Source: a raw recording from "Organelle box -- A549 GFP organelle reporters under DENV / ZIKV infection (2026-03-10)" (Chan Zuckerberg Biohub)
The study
Live A549 human lung adenocarcinoma cells, each well carrying one GFP-tagged organelle marker (NPM1, H2BC21, ACTB, SLC3A2 or G3BP1), were imaged in 3D every 6 h on a spinning-disk confocal. Conditions were two uninfected wells, one Dengue-infected and one Zika-infected. With the H2BC21 marker there are 16 Zika fields, 16 Dengue fields and 31 uninfected fields.

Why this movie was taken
It is one field of many in a systematic collection of organelle reporters with and without virus; it was not chosen for what it shows and may be uneventful. It comes from the Zika well, D2. Left panel: GFP-tagged H2BC21, a chromatin marker, as a maximum projection that may not span the cells' whole depth (gamma 0.7, fixed contrast; the brightest parts can saturate). Right panel: label-free phase of the same field, one plane. Scale 0.353 µm per pixel. There are only 4 frames, at 0, 6, 12 and 18 h after the first; filming began a few hours after virus was added, dose not given. No channel reports which cells are infected. Cells can move, divide or detach unseen between frames. Bleaching, drift and focus are not corrected.

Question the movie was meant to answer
Do the chromatin signal, the nuclei, and the number and appearance of the cells change over 18 h in a Zika-exposed well, and if so how, compared with the Dengue and uninfected wells?

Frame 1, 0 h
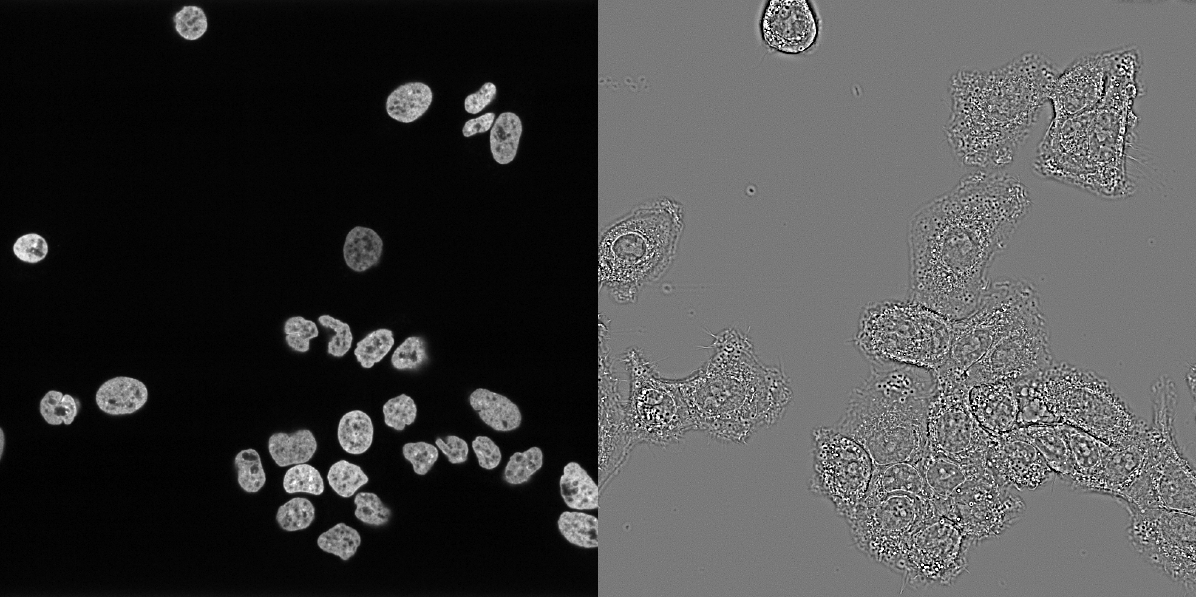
These are A549 lung epithelial cells, which normally spread, crawl and divide about once a day. Their histone H2B-GFP sits in nucleosomes, so the marker shows how chromatin is packed and would reveal mitosis or the condensation and fragmentation of dying nuclei. Zika virus copies its RNA in the cytoplasm, on remodelled ER membranes beside the nucleus, so many effects on chromatin would be indirect, through stress, cell-cycle disturbance or death. A direct route is also possible: in other work Zika's NS5 polymerase gathers in nuclei (PMC6953166), and the capsid of the related Dengue virus binds core histones (PMC3164731).

At this early stage the population looks mostly intact and in interphase. About 30 nuclei carry finely textured chromatin with dark holes, some of them probably nucleoli, which hold little H2B, and none shows a mitotic plate or apoptotic fragments. Most cells are flat, with thin ruffled margins and granular cytoplasm, joined in a loose island with open substrate around it. One cell near the top edge is rounded, but its chromatin is not mitotic; it may be poorly attached or stressed. Two small neighbouring nuclei at the upper right may be recent daughters.

Several nuclei are notched, kidney-shaped or lobed. A perinuclear viral ER compartment might press on a nucleus, but uninfected cells of this dataset carry notched and lobed nuclei too, so these shapes are not a sign of infection.

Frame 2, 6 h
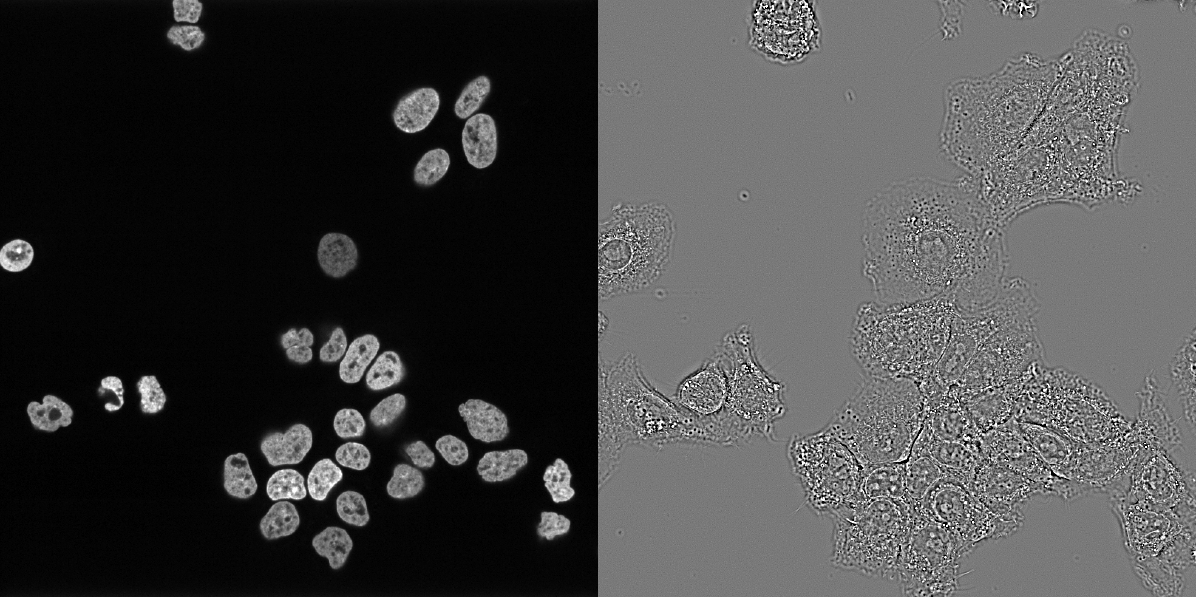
The population is still growing and remodelling rather than dying. Nuclei rise slightly, from about 30 to 32, although one has left at the left edge. Division probably accounts for much of this: in the island, one large oval nucleus is replaced by two smaller ones, and two nuclei now lie within the rounded cell at the top edge, though cell movement could also explain either. The two small upper-right nuclei have enlarged and separated, which supports the idea that they were recent daughters.

At the left, a large smooth nucleus gives way to two small, bright ones, one a crescent around a dark hollow in a rounded cell. These may be daughters, one abnormal or stressed; an indenting vacuole or early apoptosis is also possible.

Nuclear shape changes both ways: one hooked nucleus has smoothed, another stays deeply cleft, and two near the right edge look smaller and crumpled, if they are the same nuclei. No Zika-specific effect can be inferred without the control wells.

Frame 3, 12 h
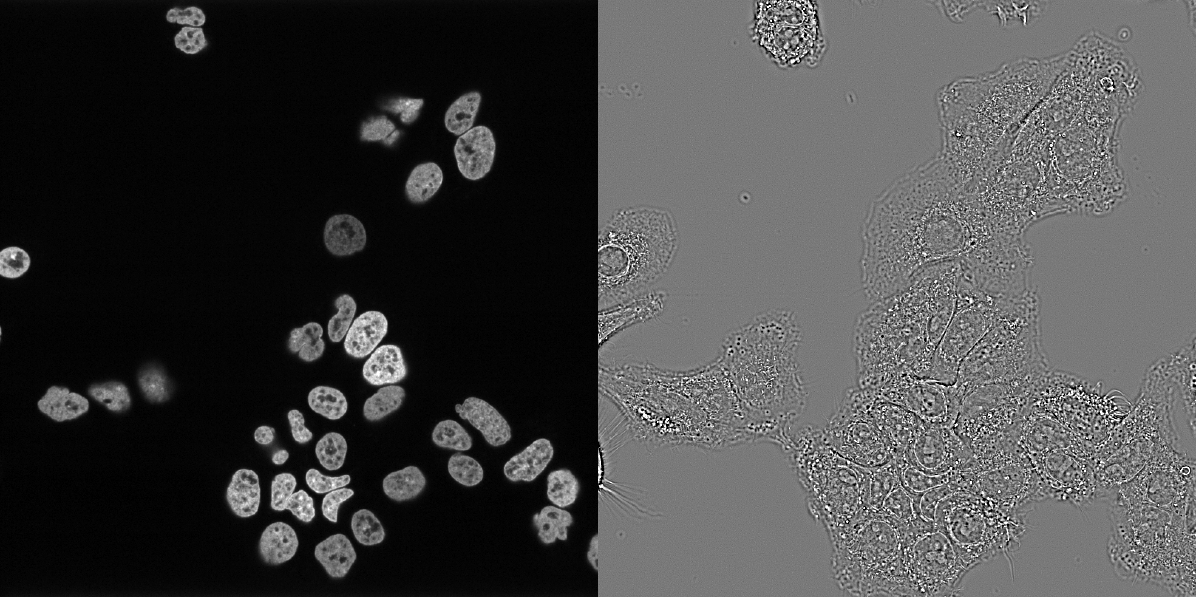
The population keeps dividing, and nuclei rise from about 32 to about 37, plus two slivers at the edges. In the lower island, two bright neighbouring nuclei are replaced by four small ones in two close pairs, one of them bent. This fits two divisions since 6 h, with daughters still re-expanding, though no mitosis was caught. In the upper island, two neighbouring nuclei have grown to nearly 200 µm² each, from about 142 and 128 µm² at 0 h, and now shine brighter. That fits cells copying their DNA and adding new histone on the way to mitosis.

Two other changes look less regular. A large notched nucleus gives way to three unequal small bodies, possibly after a faulty or multipolar division. They keep interphase-like texture, which argues against apoptosis, but together they hold only about three-quarters of the parent's projected signal, so some chromatin may lie out of view. In the upper-right group, one smooth nucleus is replaced by two ragged, blurred ones, perhaps new daughters partly out of focus.

The left-hand crescent nucleus has filled out and its cell has flattened, so apoptosis now looks unlikely. Of the crumpled right-edge nuclei, one has become round and the other deeply lobed, so only the first looks like smooth recovery. The hooked island nucleus that had smoothed is bent again, showing that such shapes come and go. The left group now touches the island through thin processes. Overall growth continues without widespread chromatin collapse, and uninfected fields of the dataset gain nuclei too.

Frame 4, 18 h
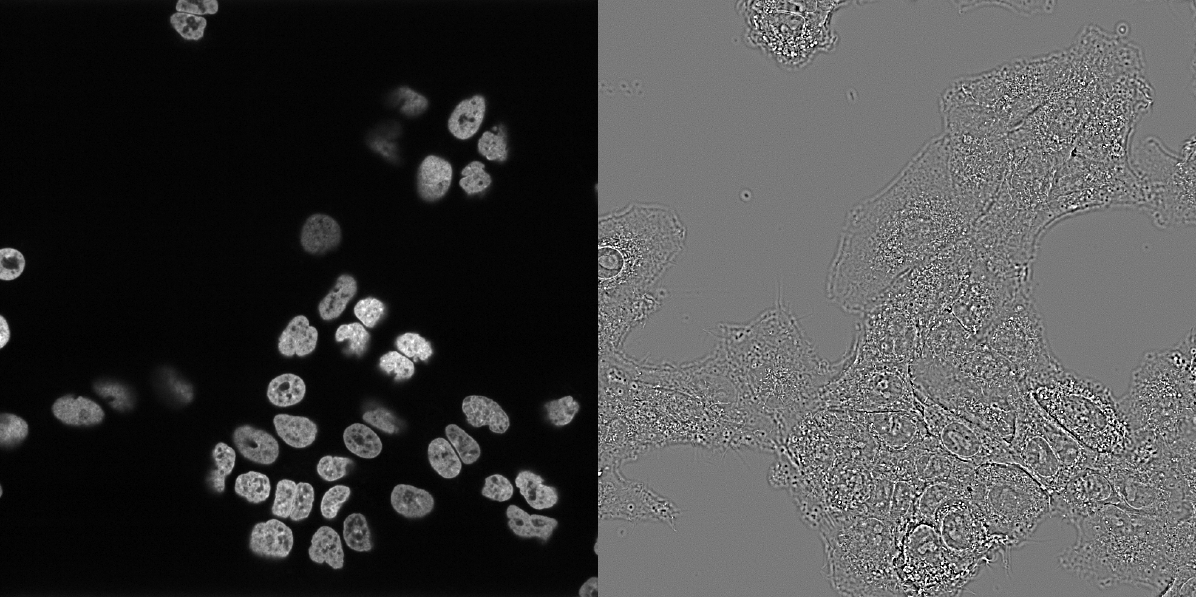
The population is still completing divisions while neighbours crawl in. Nuclei rise to about 47, counting those cut by the edges, against about 39 counted the same way at 12 h. Roughly half of this gain is arrival rather than birth, since several nuclei appear at the left and right margins. The clearest births are in the upper island, where the two large bright nuclei are replaced by four small, equally bright ones in two close pairs. Their ragged outlines fit envelopes still re-expanding after mitosis. Likewise, one large upper-right nucleus gives way to two small ones. At the left margin of the lower island, the large nucleus of a granular cell is probably replaced by two smaller, bright ones, another likely division.

The lower island's paired daughters persist, rounder or larger, so those divisions probably succeeded. The three unequal bodies are gone and two large, smooth nuclei lie in their place. Re-expansion or replacement by neighbours could explain this, so their faulty division remains unproven. The cleft island nucleus has enlarged, with shallower notches, while a right-edge nucleus stays deeply lobed.

One lower-right cell now looks thicker and more sharply bounded, but its netlike chromatin is neither fragmented nor clearly mitotic. Two neighbouring cells at the lower margin of the island are sharply bounded too, with textured interphase nuclei. Growth and crowding dominate over this interval, and nothing in it points specifically to Zika.

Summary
These A549 epithelial cells spread, crawl and divide while H2B-GFP, built into their nucleosomes, reports chromatin packing. Zika replicates in the cytoplasm on ER membranes, so many effects on chromatin would be indirect, although in other work its NS5 protein also gathers in nuclei (PMC6953166).

Visible nuclei, including those cut by the edges, rose from about 30 at 0 h to 32 at 6 h, 39 at 12 h and 47 at 18 h, through division plus clear arrival across the edges by 18 h. No mitosis was caught, but large nuclei were replaced by close pairs of small ones: at the left and in the island by 6 h, in the lower island and probably the upper-right group by 12 h, and in the upper island and upper-right group by 18 h. The two upper-island nuclei enlarged and brightened before they were replaced, as expected of cells approaching mitosis. Several daughters later enlarged or became rounder. Meanwhile the cells flattened and closed gaps, their share of the field growing from about 40% to 56%; the left group touched the island by thin processes at 12 h and broadly at 18 h. Three unequal small bodies at 12 h may mark one faulty division, but their fate is uncertain. No widespread chromatin collapse or cell loss appeared.

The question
Within this field, cell number, spreading and crowding increase across all four frames. Chromatin mostly keeps its interphase texture, and nuclei change shape and size largely as division and re-expansion would predict. Lobed nuclei are present from 0 h, some smooth out and others persist, so there is no clear trend toward deformation. Some left and upper-right nuclei blur at 12 and 18 h, probably from focus or depth, so their dimming is not evidence of chromatin loss.

Compared by one automated count, nuclei rise about 1.4-fold here, 1.5- to 2-fold in three uninfected fields, 1.5-fold in one Dengue field and 1.8-fold in another Zika field. Movement across edges affects all of these, and single fields cannot rank the wells. Typical nuclear brightness falls about 15% here, within the 4 to 33% fall of the uninfected fields, so it is not a Zika signature. The Dengue field is out of focus at 18 h and cannot be compared for brightness. Notched, lobed and blurred nuclei occur without virus too. No Zika-specific change is therefore evident in this field. That fits other work in which A549 cells given low doses of Zika kept their confluency for six days unless the RNA sensor RIG-I was missing (PMC7349056). Because infected cells are unmarked and few fields were compared, slow, rare or subtle effects remain possible.

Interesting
1. Neighbouring bright nuclei seem to divide within the same 6 h interval: two in the lower island by 12 h, two in the upper island by 18 h. They may be sister cells sharing cycle timing and reporter level. Confidence is moderate to high for the divisions and low for kinship. Imaging every 10 minutes through a full cycle would test this.

2. One broad, flat cell above the island keeps a single, dim nucleus throughout while neighbours divide. It could be slow-cycling, senescent or simply a low expresser. An uninfected field holds a similar broad cell, with two dim nuclei that also persist for 18 h, so virus is not needed to explain it. Confidence is high that the nucleus stays dim and moderate that it is the same cell; the cause is a guess. DNA content, EdU uptake and senescence staining would separate these.

3. The rounded top cell appears to hold two nuclei from 6 h and spreads only modestly by 18 h. Failed cytokinesis is possible, as are two tightly attached daughters. Confidence is low, and paired nuclei within one cell also occur without virus. A membrane marker in 3D would show whether a boundary separates them, and viral envelope staining with matched controls would test any link to Zika.

4. The three unequal bodies at 12 h deserve a closer look, because in other work Zika and Dengue raise centriole-like foci in HeLa cells, and Zika can drive multipolar spindles there (PMC5303270). Clustered irregular nuclear pieces also appear in an uninfected field here, so confidence in any viral link is very low. Counting such events in every field, with spindle and infection stains, would test it.

